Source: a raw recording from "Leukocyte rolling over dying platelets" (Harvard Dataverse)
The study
Leukocytes are perfused through flow chambers over surface-bound platelets, dying or healthy, at different shear rates, to assess binding kinetics and interaction strength. The archive does not say which recordings have which platelets; species, leukocyte subtype and dye are also not given.

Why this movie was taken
It is the sixth of eight recordings made in sequence in one 300 µm wide channel with shear stepped up (100, 100, 300, 300, 300, 600, 1800, 1800 per second), starting 25 min after the first. Shear here is 600 per second (file name). 'Spread' in the file name is inferred to mean spread, probably healthy, platelets. Notes list 100 µg/ml fibrinogen, presumably the coating. Grey is TRITC fluorescence of labelled cells, inferred from size to be leukocytes; platelets are not visible. Flow runs bottom to top (inferred). Single plane view, 40x, 0.425 µm per pixel, field 218 x 166 µm; 301 frames, 0 to 299.4 s, 1 s apart (first interval 0.5 s). Exposure is 80 ms, so free-flowing cells may appear as streaks, and cells can move more than their own diameter between frames, which makes tracking uncertain. Time of flow onset is unknown. Contrast is fixed (gamma 0.75); frames are downscaled. The recording was not chosen for its content and may be uneventful.

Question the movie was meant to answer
How do leukocytes interact with the platelet-covered surface at this shear rate: do they arrive, move, stop or leave, and how do their number and speed behave over the five minutes?

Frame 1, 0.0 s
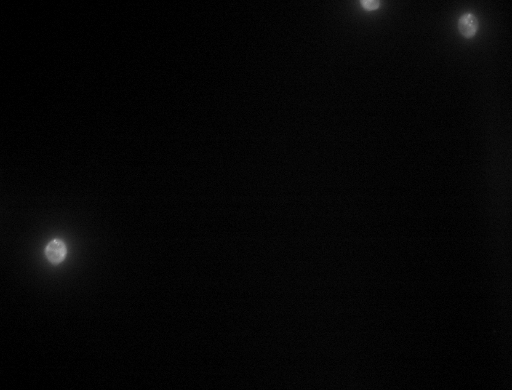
Leukocytes are being carried over a lawn of surface-bound, unlabelled platelets, where adhesion bonds must hold each cell against the drag of the flow. In other work, PSGL-1 on leukocytes binds P-selectin on activated platelets. These bonds form and break quickly, so the cell is slowed and rolls; the integrin Mac-1 can then arrest it by binding platelet GPIbα or fibrinogen. Which receptors act here is unknown, and the platelets are only probably spread and healthy. Raising shear to 600 per second loads each bond more heavily and shortens the time available for new ones to form, so the recording tests whether cells can still be captured, roll, stop or let go.

At the start, the surface holds few leukocytes: two whole cells and one cut by the downstream edge, while the close-up region has none. All three are sharp. A free cell skimming the wall at this shear should travel at roughly millimetres per second and smear across much of the field in 80 ms, so these cells are probably already tethered, whether rolling or arrested. They are about 9 to 12 µm across, compact and slightly elongated along the flow, with no flattened, spread outline. One frame cannot show their speed, or whether they were captured here or rolled in from upstream.

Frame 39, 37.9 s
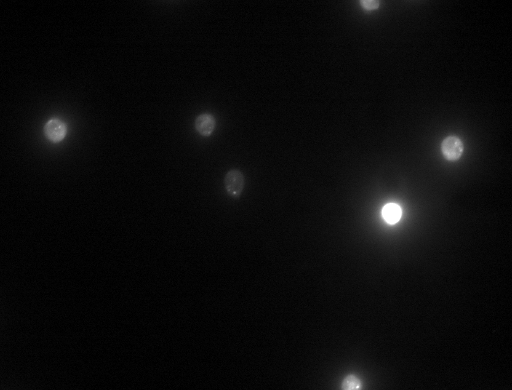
Bonds to the platelet lawn are slowing the leukocytes without stopping most of them, so the cells travel across it as rollers. They move downstream at mostly 1 to 14 µm/s, with single-second advances up to about 24 µm, still far slower than the roughly millimetre or more per second expected of a free cell at the wall. The bright spots inside them change position, consistent with rotation. Such slow travel fits fast-cycling, selectin-like bonds, although the receptor remains unknown.

Speed varies even within one cell. The slowest leukocyte crept at about 1 µm/s, then covered some 20 µm in the last 6 s, perhaps after losing bonds. The dimly labelled cell instead slowed from about 6 to 2.5 µm/s, perhaps on a stickier patch of platelets. Only the cell at the downstream edge stayed put, so it is arrested.

Leukocytes on the surface rose from three to seven, with others passing through. Newcomers mostly appear near the upstream edge, suggesting they were captured earlier and rolled in.

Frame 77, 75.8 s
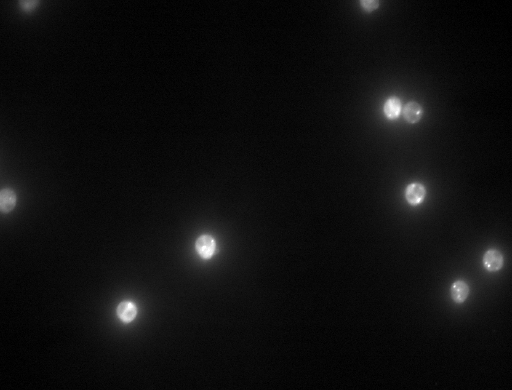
The platelet surface is working as a rolling lane with high turnover: its bonds slow leukocytes but rarely hold them. All six cells that were mobile at 37.9 s have rolled out downstream, while the arrested cell at that edge has not moved. Most speeds are about 1 to 10 µm/s. The slow cell at the side of the field kept to roughly 1 to 3 µm/s, so its earlier 20 µm advance did not begin a lasting release. Other cells lurched: one advanced about 33 µm between two frames near 68 s. In the last second one of two bright neighbours jumped at least 46 µm; one was blurred along the flow just beforehand, as if caught mid-slip. This probably reflects brief loss of nearly all load-bearing bonds.

The number on the surface dipped to about six near 63 s, then reached ten, so cells are arriving in bursts rather than building up as firmly stuck cells. Most newcomers fit rolling in from upstream. Two now sit side by side, but that last jump brought one of them there, so a chance meeting is likely.

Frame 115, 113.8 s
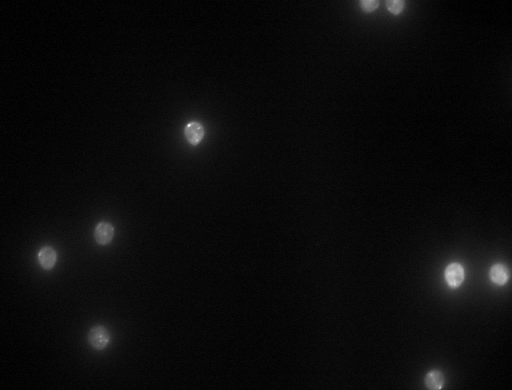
The platelet lawn keeps passing leukocytes along without collecting them: within about 30 s all nine rollers from 75.8 s had gone, and only the arrested cell remains. Numbers fell from ten to six near 108 s, then returned to nine as newcomers rolled in. No further cell has clearly arrested.

Shear is nominally shared, so the speed differences probably reflect how many bonds each cell holds or how sticky its patch of platelets is. One newcomer has crept at about 1.5 to 3 µm/s for 25 s. Another rolled in at the upstream edge near 102 s, slipped about 24 and then 31 µm in successive seconds, braked to 7 or 8 µm/s and crossed the downstream half at about 11 µm/s, as if it lost most of its bonds and then regained them. Most others moved at 3 to 9 µm/s. Several rollers have a slightly pointed upstream end, consistent with rear bonds bearing the drag.

The side-by-side pair from 75.8 s separated at once, one leaving at 12 to 19 µm/s, favouring a chance meeting over adhesion.

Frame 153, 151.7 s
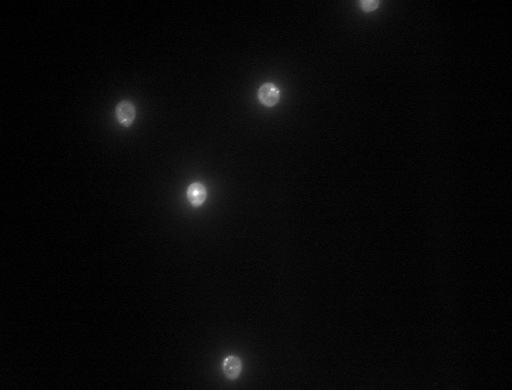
The platelet lawn goes on passing leukocytes along, but supply from upstream has thinned. After holding at eight or nine, numbers on the surface fell to six and then stayed near five, because the eight rollers of 113.8 s left downstream while only four clear newcomers rolled in. Speeds overlap the earlier range, so fewer arrivals explain the drop better than weaker adhesion, though why supply fell is not visible.

Rollers move very differently side by side. One leukocyte overtook a slower neighbour in lurches, twice advancing about 24 µm in a second. Another drew level with two neighbours, crept at about 3 µm/s beside them, then slipped some 37 µm in one second and braked to about 9 µm/s. Local flow should barely differ over such distances, which favours differences in bond number, receptor density or platelet patch. Another roller settled from about 6 to 3.6 µm/s, while its bright spots kept changing position, consistent with rotation. The slowest, dimly labelled cell held about 2 to 4 µm/s for 25 s yet never stopped, so slow rolling alone did not lead to arrest. The one arrested leukocyte has now held for about 150 s.

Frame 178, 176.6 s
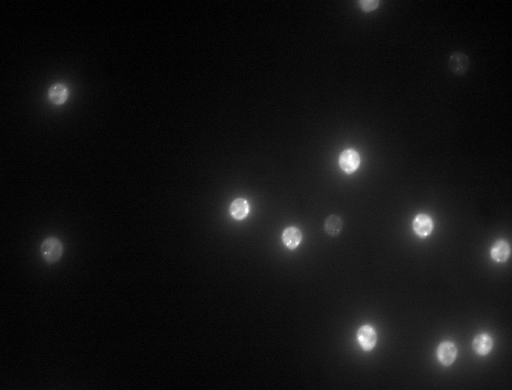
The platelet lawn is now handling a fresh wave of leukocytes, so the thin supply at 151.7 s was a gap rather than a lasting decline. All four rollers from then left downstream by 168.7 s, while at least a dozen newcomers rolled in, mostly from upstream. The count stayed at five until 155.7 s, then climbed to 13, the most yet.

Newcomers move mostly at about 2 to 14 µm/s, much like earlier rollers, and none has clearly stopped. The rise therefore reflects more arrivals, not tighter binding. One bright leukocyte slowed from about 5 to 2 µm/s, its upstream end pointed, then sped up to 7, consistent with rear bonds briefly holding and then giving way. A dimly labelled cell averaged about 17 µm/s for 7 s, ending with two steps of 25 to 29 µm, and left downstream, so some rollers are only lightly held.

One roller at 172.7 s trailed a blurred ghost just upstream of its sharp image, and only one cell was there a second before and after. It probably slipped some 9 µm within the 80 ms exposure and was braked again. The arrested cell has held for about 175 s.

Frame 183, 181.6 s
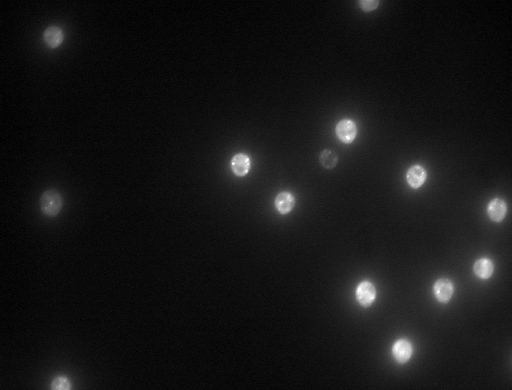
The platelet lawn is still passing the wave of leukocytes downstream, and the bonds under each roller can give way within seconds. All eleven rollers present throughout kept moving, averaging only about 2.5 to 6.5 µm/s, yet single cells varied more over one-second steps. Two neighbours about 15 µm apart show this best. One crept at 2 to 3 µm/s, then jumped to about 13 and eased to 9. The other slowed from about 6 to 3 µm/s with a pointed upstream end, then sped up to about 8. Their opposite early trends argue against a shared change in flow. They fit each cell's few load-bearing bonds forming and breaking independently, although sticky and bare platelet patches could do the same.

Two newcomers rolled in and one dim cell left in uneven steps of about 4 to 12 µm/s, raising the count to 14, a new high. Arrivals outpaced departures, and no roller joined the arrested cell, now held for about 180 s.

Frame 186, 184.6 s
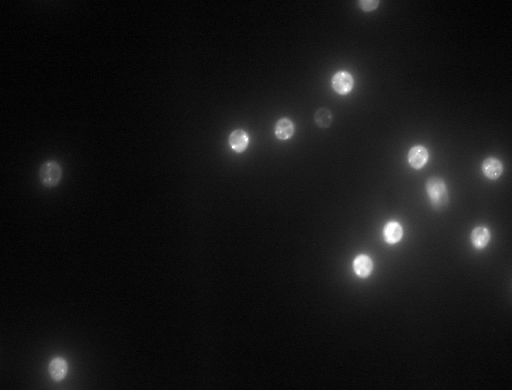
The bonds holding the rollers are giving way in brief slips that are far faster than the cells' usual pace. One bright leukocyte travelled about 28 µm in a second, overtaking a neighbour 12 to 14 µm to its side, then eased to about 10 µm/s. Another slowed from about 10 to 7 µm/s, then jumped about 26 µm, appearing blurred and lengthened to about 15 µm along the flow. A free cell should smear much further in one exposure, so this one was probably caught mid-slip, still partly restrained, much like the roller imaged with a blurred ghost at 172.7 s. The likely cause is a momentary loss of load-bearing bonds followed by recapture, though the blurred cell has not yet been seen to slow.

Most other cells kept to 2 to 7 µm/s, arguing against a flow surge. One leukocyte left at about 14 µm/s and none clearly arrived, leaving 13, including the same lone arrested cell.

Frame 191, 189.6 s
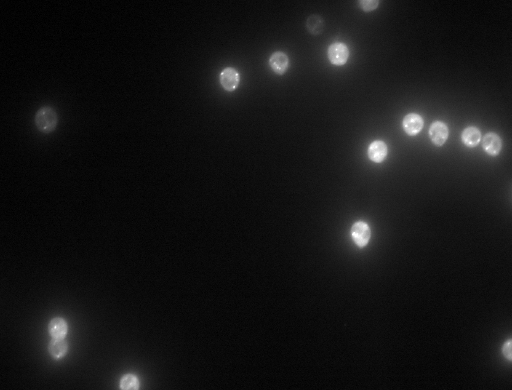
The platelet lawn has recaptured the slipping leukocyte, so its blur at 184.6 s was a brief, incomplete release. It moved about 11 µm in the next second, came back sharp and compact, and then slowed to roughly 2 to 6 µm/s. This fits bonds reforming quickly enough at this shear to brake a cell within a second or two.

Crowding now brings rollers into contact, yet most pass without sticking. The recaptured cell touched its neighbour and then drew apart, and a dim leukocyte passed a slower bright one at uneven speeds of about 3 to 14 µm/s. Another advanced 43 µm in 5 s to overtake a cell creeping at 2 µm/s. Near the upstream edge, one leukocyte slowed from about 8 to 1 µm/s and a newcomer rolling at 4 to 5 µm/s caught up; whether these two adhere is unclear.

Three newcomers and no departures raise the count to 16, the highest yet. Only the original cell remains arrested, so crowding still reflects arrivals.

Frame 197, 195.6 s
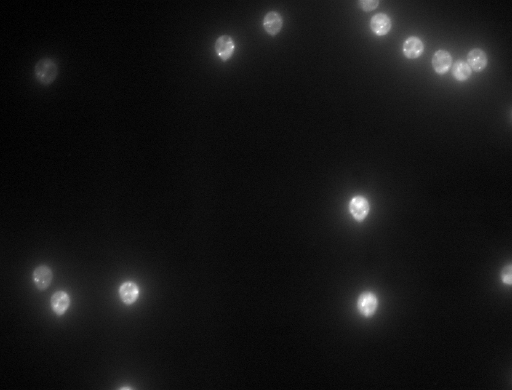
Contact between crowded rollers slows or diverts them at most, and their platelet bonds still set the pace. Near the upstream edge, the dim leukocyte stepped about 7 µm sideways, rolled around its slower neighbour and drew ahead, which resolves the open question from 189.6 s against stable adhesion. Two cells among the downstream cluster touched for about two seconds. One then advanced some 10 µm while the other held at about 1 µm/s, before the second jumped about 14 µm and closed the gap.

Stops and slips still occur independently: two neighbours slowed from about 4–5 to 1–2 µm/s while others surged to 13–16 µm/s and braked again, arguing against a flow change. A newcomer covered about 36 µm in one second yet was imaged sharply, so at that moment it was moving far slower than a free cell and bonds probably still restrained it.

Two leukocytes left and two arrived, holding the count at 16. Supply and loss are briefly balanced, and only the original cell remains arrested, now for about 195 s.

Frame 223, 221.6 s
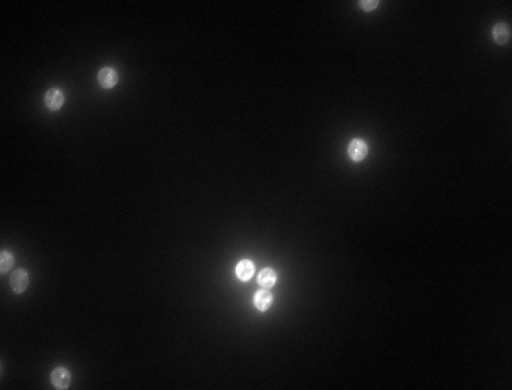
The platelet lawn has cleared the wave: fewer leukocytes are arriving, and the crowd is rolling out rather than sticking. The downstream cluster left within 9 s, and the count fell from 16 to about 10 at 204.6 s. Newcomers raised it to about 14 before it settled near 12. Dense packing therefore did not recruit further arrest.

Each roller still largely keeps its own pace. One leukocyte crossed 87 µm in 26 s at about 3 µm/s without stopping. A cell that entered behind it rolled at 4 to 7 µm/s and passed it. Two others crossed almost the whole field without settling, one averaging about 20 µm/s for 8 s and one about 15 µm/s for 10 s. A third alternated spells at 4 to 10 µm/s with jumps of 26 to 31 µm, then braked to 6 to 10 µm/s beside the arrested cell and went on. Sustained differences like these suggest lasting differences in receptor density or platelet patch, as well as chance bond breakage.

Mid-field, two followers caught a slower leader, forming a tight trio; contact does not yet show adhesion. The original cell alone remains arrested, now for about 220 s.

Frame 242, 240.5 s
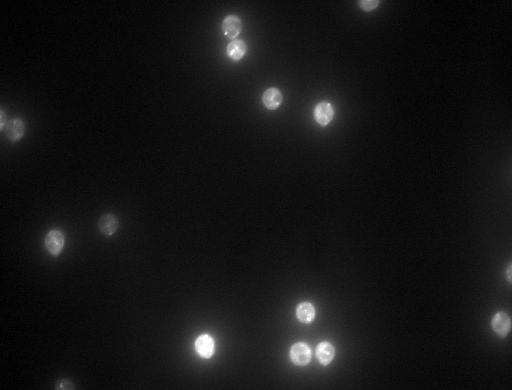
The platelet lawn is taking up another wave of leukocytes, so the fall reported at 221.6 s was a lull in supply. The count stayed at about 11 to 13, then climbed to 16 as newcomers rolled in from upstream. They move mostly at 2 to 12 µm/s, within the earlier range, and none has stopped, so more arrivals rather than firmer adhesion explain the rise. Only the original cell remains arrested, for about 240 s.

The mid-field trio did not hold together. Its rearmost cell, upstream end pointed, slipped about 34 µm in a single second near 226 s, passed both partners and was braked to about 3 µm/s some 20 µm ahead. That fits rear bonds loading, breaking and quickly reforming. One of the pair left behind later surged to 9 to 14 µm/s and caught it. Platelet bonds, renewed separately under each cell, probably set these paces, since contact neither held the trio nor stopped the slip.

Two leukocytes at the side of the field did stay together for 19 s at about 3 µm/s while swapping the lead. Loose adhesion or simply matched rolling speeds could explain this.

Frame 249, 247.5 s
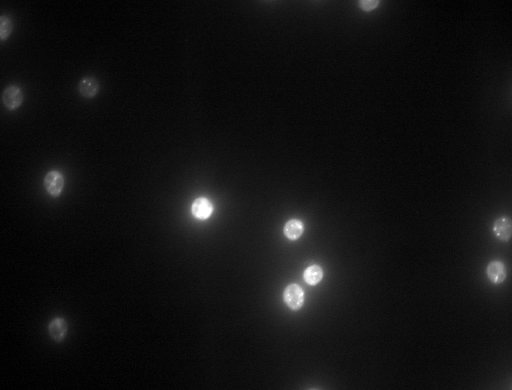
The platelet lawn is letting the front of the latest wave roll out while supply from upstream pauses: four leukocytes left downstream and no newcomer fully entered, so the count fell from 16 to about 12. A glow at the upstream edge may be the next arrival. Most remaining rollers average 2 to 8 µm/s, within the earlier range, and only the original cell stays arrested.

Contacts again failed to bind cells together. The follower that had caught its leader stepped about 4 µm sideways, passed it and left first. The touching side pair of 240.5 s separated to about 30 µm, one at 2 µm/s and the other starting near 11 µm/s, so matched rolling speeds explain their 19 s together better than adhesion.

The brightest leukocyte advanced 59 µm in steps of about 3 to 20 µm/s. A neighbour's upstream end drew to a point as it slowed to about 4 µm/s, then rounded as it sped up to 6 or 7, consistent with a rear bond loading and then breaking.

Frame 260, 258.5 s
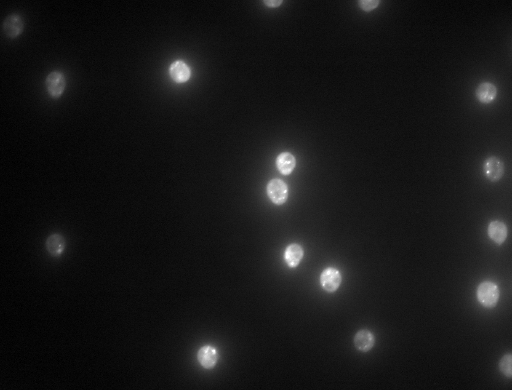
The platelet lawn is receiving the next wave of leukocytes, which confirms that the glow at the upstream edge was an arriving cell. About seven newcomers entered and two rollers left, so the count rose from 12 to 17, the highest yet. Only the original cell stays arrested.

Bonds still fail cell by cell. Between 254.5 and 256.5 s, three separated rollers surged from about 1–2 to 9–10 µm/s, but most others kept to 1–4 µm/s, so a flow surge is unlikely. Meanwhile another leukocyte held about 6–11 µm/s across 97 µm, perhaps with fewer receptors.

Along one side, two neighbours crept at 1–2 µm/s for about 7 s without stopping; then one reached about 7. A stickier platelet patch, or slower flow if the channel wall is near, could explain this.

A mid-field pair repeatedly touched and parted while averaging about 4 µm/s, so loose adhesion and matched rolling both remain possible.

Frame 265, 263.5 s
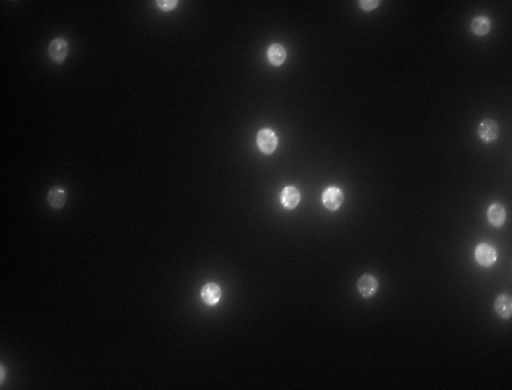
The platelet lawn is still passing the latest wave along as rollers. Two leukocytes left downstream and one is only partly in view at the side near the upstream edge, so the count eased from 17 to about 16. Only the original cell stays arrested, now for about 263 s.

Bonds keep turning over separately under each cell. Of two leukocytes about 18 µm apart across the flow, one accelerated from about 4 to 11 µm/s while the other slowed from 6 to 3, so the trailing cell drew level. Elsewhere, several rollers slowed from about 7 to 2–3 µm/s as others sped up, which again argues against a flow change.

The mid-field pair of 258.5 s, in contact at the start, separated to about 37 µm, one leading at 7–13 µm/s, so matched rolling now fits better than adhesion.

Along the side, one creeping leukocyte kept to 1–2 µm/s throughout, while the cell just behind it, only some 4 µm further in, sped up from about 2 to 4–6. A difference that large over so short a distance favours bonds or platelet patch over slower flow near a wall, though it does not exclude a wall effect.

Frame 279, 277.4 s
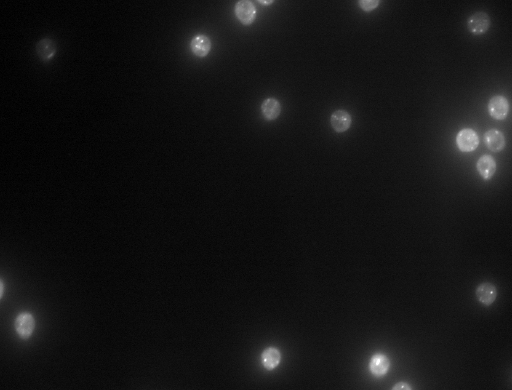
The platelet lawn is still taking up leukocytes slightly faster than it releases them: seven entered and five left, raising the count to about 18, including those cut by the edges. The newcomers roll at roughly 1 to 15 µm/s, and only the original cell stays arrested, now for about 277 s, so this rise again reflects arrivals.

Two mid-field leukocytes rolling near 7 µm/s caught a third at about 3, and all three drew level at 270.5 s. The faster two then pulled ahead, one briefly touching the slower cell, so contact again did not bind them. Behind them, a newcomer held about 10 µm/s for 12 s across roughly 119 µm and passed a cell averaging 5, consistent with a lasting difference in receptor density.

In the crowd along one side, a leukocyte crept at about 1 µm/s with a pointed upstream end, as if held by rear bonds, while a neighbour passed it at about 6 to 8. This favours bond differences over slow near-wall flow.

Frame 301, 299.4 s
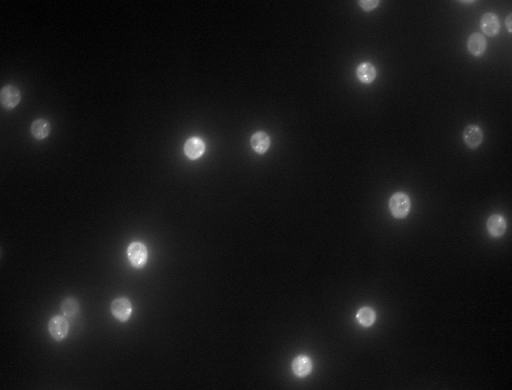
The platelet lawn ends the recording as it began, slowing leukocytes into rollers without keeping them. Numbers dipped from 18 to about 15 as cells left downstream, then newcomers raised them to about 19, the most yet. Speeds mostly stayed near 2 to 14 µm/s, so the rise still reflects supply.

One leukocyte held about 4 to 5 µm/s over 92 µm, suggesting balanced bond formation and breakage. Of two cells level at 292.4 s, one covered about 39 µm in 3 s and the other only 7, again favouring bonds specific to each cell. Another roller came against the arrested cell at 295.4 s, rolled round its side and left within 3 s, so contact did not hold it.

Slips continue. At 294.4 s one roller trailed a faint ghost upstream, probably slipping within the exposure. In the last second a sharp, dimly labelled newcomer probably advanced about 29 µm and was imaged blurred beside another roller, most likely mid-slip; whether it was braked lies beyond the recording.

Across five minutes, numbers rose in waves while typical mid-field speeds showed no sustained trend. The sole clearly arrested cell was present from the start, so stable arrest is rare here.

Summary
Leukocytes were slowed by bonds to a platelet surface, which probably formed and broke fast enough to let the cells roll at mostly 1 to 14 µm/s. A free cell near the wall should move roughly 100 times faster. Shifting bright spots suggested rotation, and pointed upstream ends suggested loaded rear bonds. Selectin-like bonds would fit; in other work with platelets on fibrinogen, blocking P-selectin or PSGL-1 abolished neutrophil adhesion (PMC12867151). The receptors here are unknown.

Three cells were in view at 0 s. Numbers reached about ten by 75.8 s, fell to five at 151.7 s, rose to 16 by 189.6 s, dipped to about 10 at 204.6 s and ended near 19. Most newcomers appeared from upstream, and mid-field speeds stayed in a similar range, so changing supply best explains these waves. From the first minute to the last second, single cells also slipped 20 to 37 µm or more in one second, and most were braked again. Crowding and contact did not visibly recruit arrest. One leukocyte, already present at 0 s, held throughout.

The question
The movie answers partly. At this nominal shear, leukocytes mostly arrive already rolling from upstream, speed up and slow down, and leave downstream. Lasting stops are rare: one cell at the downstream edge is arrested in every frame, and no tracked roller was found to pause for as long as five seconds. A cell sits at that same site throughout the preceding 300 per second and following 1800 per second recordings, so it probably bound before this shear began. Numbers rose unevenly from three to about 19 (compare 0, 151.7, 189.6, 204.6 and 299.4 s), while typical mid-field speed showed no sustained trend. The stretches around 103 to 125 s, 176 to 205 s and 225 to 229 s show the rolling, slips and recapture best.

The movie cannot give true capture rates, bond strength or receptor identity. Tracking at 1 s is uncertain for the fastest cells. Rolling was slower in the preceding 300 per second recording (median about 2.6 against 5 to 6 µm/s) and faster in the following 1800 per second one (near 12), as expected if force hastens bond rupture, but shear and elapsed time change together in that sequence.

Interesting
First, most slips ended in braking within about two seconds while neighbours kept their pace, though two cells near 195 to 216 s stayed at 15 to 20 µm/s for 8 to 10 s. In two frames a roller seems to have slipped and been braked within a single 80 ms exposure. This could mean that a few bonds carry each roller and reform very quickly. I am fairly confident of the braking but less so of the bond explanation. Faster imaging with graded P-selectin or PSGL-1 blockade would test it.

Second, each leukocyte kept its own pace: speed over the first half of a cell's path strongly predicted speed over the second (rank correlation about 0.8 across some 90 cells), even beside neighbours moving differently. Cells may differ in receptor density, or platelet tracks may differ in stickiness. I am confident of the pattern, moderately of the cause. Labelling receptors and platelets while tracking each cell's path would separate these.

Third, leukocytes near the two sides of the field rolled more slowly than those in the middle (median about 5 against 7 µm/s). Slower flow toward the channel's side walls could contribute, although fast and slow cells also passed each other at the sides. My confidence in that cause is low, since the walls are not visible. Repeating the tracking across the full channel width would test it. Entry positions did not cluster beyond chance, so fixed upstream capture tracks are not supported.

